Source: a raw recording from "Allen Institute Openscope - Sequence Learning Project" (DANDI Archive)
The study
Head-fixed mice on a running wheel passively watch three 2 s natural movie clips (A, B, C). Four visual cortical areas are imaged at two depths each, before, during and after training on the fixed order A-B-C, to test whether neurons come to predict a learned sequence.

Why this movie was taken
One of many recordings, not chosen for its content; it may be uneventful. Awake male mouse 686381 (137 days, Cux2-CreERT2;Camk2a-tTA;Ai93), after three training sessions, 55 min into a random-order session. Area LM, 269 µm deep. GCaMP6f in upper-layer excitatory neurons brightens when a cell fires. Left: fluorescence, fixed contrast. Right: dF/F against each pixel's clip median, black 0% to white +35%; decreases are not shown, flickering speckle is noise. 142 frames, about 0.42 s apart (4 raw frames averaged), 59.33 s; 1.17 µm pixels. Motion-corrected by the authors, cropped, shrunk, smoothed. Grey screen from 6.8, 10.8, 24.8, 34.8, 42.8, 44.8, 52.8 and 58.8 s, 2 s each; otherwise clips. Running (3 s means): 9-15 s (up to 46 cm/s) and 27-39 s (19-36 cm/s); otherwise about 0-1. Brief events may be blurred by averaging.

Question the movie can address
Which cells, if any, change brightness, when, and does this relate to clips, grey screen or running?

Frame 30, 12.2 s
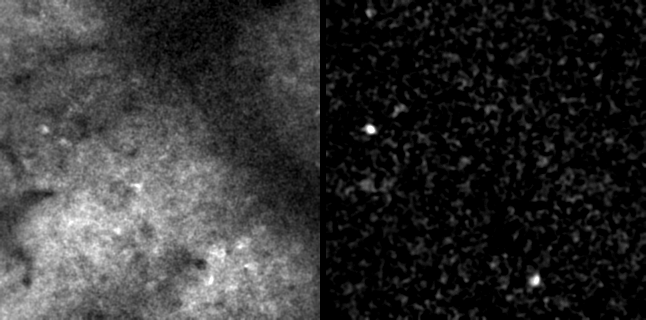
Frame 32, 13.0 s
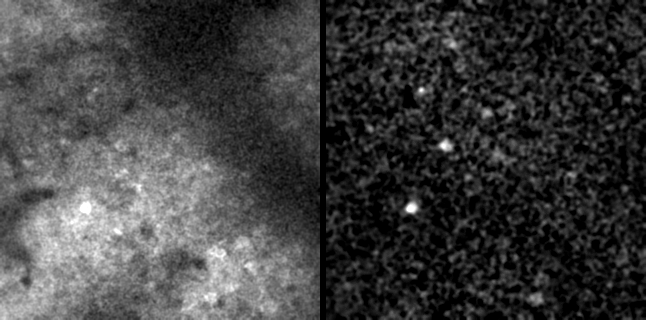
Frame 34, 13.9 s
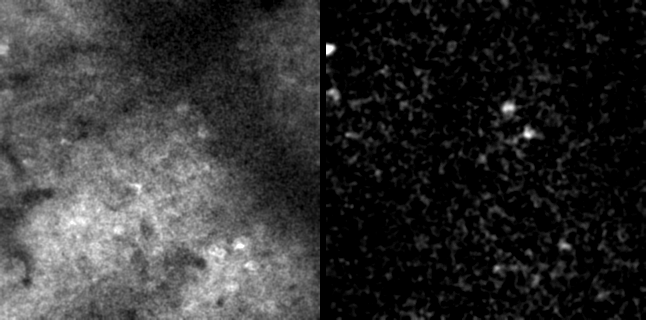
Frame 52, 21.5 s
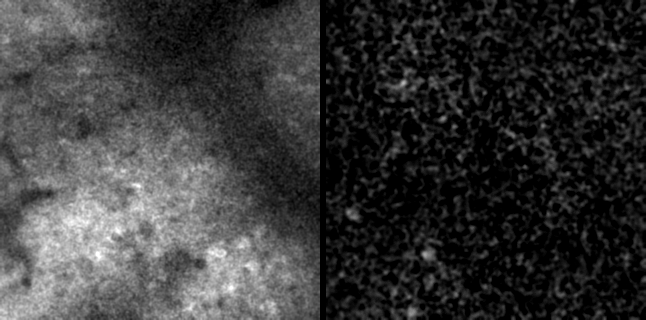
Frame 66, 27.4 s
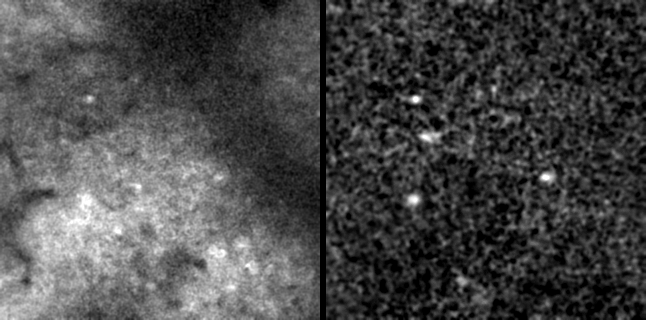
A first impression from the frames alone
Possible late-clip-A response in one neuron and its close neighbour, missed by the notes. In the sheets the neuron is bright at 6.7 s and weakly raised at the same place at 10.1 and 20.2 s. All three samples fall late in a showing of clip A, about 1.9, 1.3 and 1.4 s after onset; the notes date the first rise to 6.3 s. A spot just below it is raised at 18.5 and 30.3 s, 1.7 and 1.5 s into two other A clips. Five of the six late-A samples shown therefore have activity within about a soma width; 56.4 s does not. The displayed late-B and late-C samples show none at these two spots. This would be a better image-locked repeat than the two B-clip cells named in the summary, and it weakens the claim that repeats mostly recruit different cells. Amplitude varies greatly and some rises are near noise. The match was found after looking at many cells, so chance is not excluded.

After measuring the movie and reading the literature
Faint spot repeatedly brightens late in clip A
In one minute of recording from one mouse, a faint spot, probably a brain cell, brightened near the end of film A on six of nine showings and in none of 22 other periods, while its brighter neighbour did so on four of nine and also fired strongly to a blank screen.

The test this claim most needs, all showings in the session at full rate and before versus after training, cannot be run here. The one cross-session test possible came out against it: the same field five days earlier, 10 µm shallower, shows nothing at the spot's position in six of six A showings. The depth difference means the spot may simply be out of plane.

The first reader proposed that a bright upper-left neuron and a spot just below it both respond late in clip A. They must be separated.

The bright neuron rises late in four of nine A showings. It also has its second-largest event, 68% above baseline, starting 1.6 s into a grey screen at 26.4 s, which the reader did not report. Its late-A preference is p = 0.05-0.09 before allowing for search. It is not an A-only cell. The grey event comes just before a running bout, a single coincidence that decides nothing.

The spot below is better supported. It brightens at 0.4, 16.3, 18.4, 20.5, 30.1 and 58.2 s, each 1.3-1.7 s into clip A: six of nine A showings and none of 22 other periods. The reader cited two of the six. Without those two showings it is four of seven versus none of 22, p = 0.0015. Corrected over 119 active spots, all clips and ten windows, p is about 0.005. Against this, the 16.3 s event is near noise, three A showings are silent, and at the strictest event threshold the count is five of nine and p is 0.03-0.10.

All six events share one footprint, 13 µm from the bright cell; in-plane shift is at most 0.1 px. The spot stays flat when its neighbour is brightest at 6.7 s. Frame averaging, the median baseline and smoothing could blur events but could not tie them to clip A; the one-minute excerpt is the real limit.

Seen: a spot repeatedly brightening late in A. Untested: that it is a soma, that image content drives it, and whether training shaped it. Clip-locked spots of some kind pass a corrected test in two of five other movies and sit at p = 0.05 in a third.

This is ordinary. Nearest opened paper, PMC8397750, shows V1 neurons answering repeated natural movies sparsely, at precise times, with variable gain; PMC8397766 shows response peaks lost between sessions. What remains new is one spot in LM. The claim that repeats recruit different cells is weakened only by this one spot.

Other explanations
1. Chance after searching many cells. Spot 2: about 10-12% (p = 0.005 corrected at thresholds 3-4, but 0.03-0.10 at threshold 5). Cell 1: about 50%.
2. Bleed or neuropil from cell 1: about 3%. For: 13 µm apart, both raised at 18.4 and 20.5 s. Against: spot 2 stays at -0.7 to 0 SD at cell 1's 6.7-7.1 s peak and does not cross 2 SD in the 26.4-27.2 s one; in four of six events cell 1 is not raised. The negative correlation (-0.34) is partly made by the surround filter and is not used as evidence.
3. Motion or focus change locked to clips: about 2%. In-plane shifts <=0.1 px; image match normal in all six frames; a known shift was recovered. Slow axial drift was not tested separately.
4. Running or arousal. Spot 2: unlikely, five of six events at rest. Cell 1's grey event begins at 26.4 s, just before running recorded from about 27 s; one case, so undecided.
5. Learned anticipation of clip B at the end of A: about 3%. For: trained mouse, late timing, silent in the earlier movie. Against: that movie is also after training and at another depth; no untrained session was available.

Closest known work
Nearest: PMC8397750 (opened, passages). Mouse V1 neurons answer a repeated natural movie with sparse, precise but stochastic spiking episodes, stable in time and unstable in gain. Same: fixed moment, missed trials, variable size. Differs: V1, 30 trials, GCaMP6s, no LM, no 2 s clips in random order. Left as new: only this instance in LM, n = 1 spot.
PMC8397766 (opened, passages): V1 movie responses gain and lose peaks over weeks. Same: our spot is silent in the other session. Differs: V1; our depth mismatch.
PMC7018721 (abstract only): images carried by sparse, variable V1 populations.
PMC10619982 (abstract only): movie-fields, firing in particular movie segments.
PMC10849505 (abstract only): V1 sequence learning, more activity at an omitted expected stimulus; bears only on the anticipation rival.

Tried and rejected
Rejected: A-only tuning of cell 1 (grey event); bleed, in-plane motion for spot 2.
Made unlikely, not excluded: chance for spot 2.
Cross-session matching control: a main-movie spot (199,87) rises at the end of clip C in 4 of 5 C showings (window count 4/5 versus 0/25), and an earlier-session spot (218,91), 19,4 px away as registration predicts, in 6 of 8 versus 0 of 22. Against it: the main-movie spot also has two onsets away from any C ending (27.2 s, 10.8 SD, and 31.0 s, 3.5 SD), so it is not C-only.
Processing: the 4-frame average (0.42 s) limits phase precision to about one frame and could blur short events but cannot create repeats at one clip phase. The fixed median baseline and smoothing cannot tie events to A. The left panel saturates on cell 1 at 6.7-7.1 s, so its peak is underestimated. The local-contrast filter pushes spot 2 down to -3.7 when cell 1 is bright, but the unfiltered trace there is also flat (-3 to 1%). The excerpt (9 A showings from one minute) is the main limit.
Not run: 10 Hz traces, whole session, pre-training session.

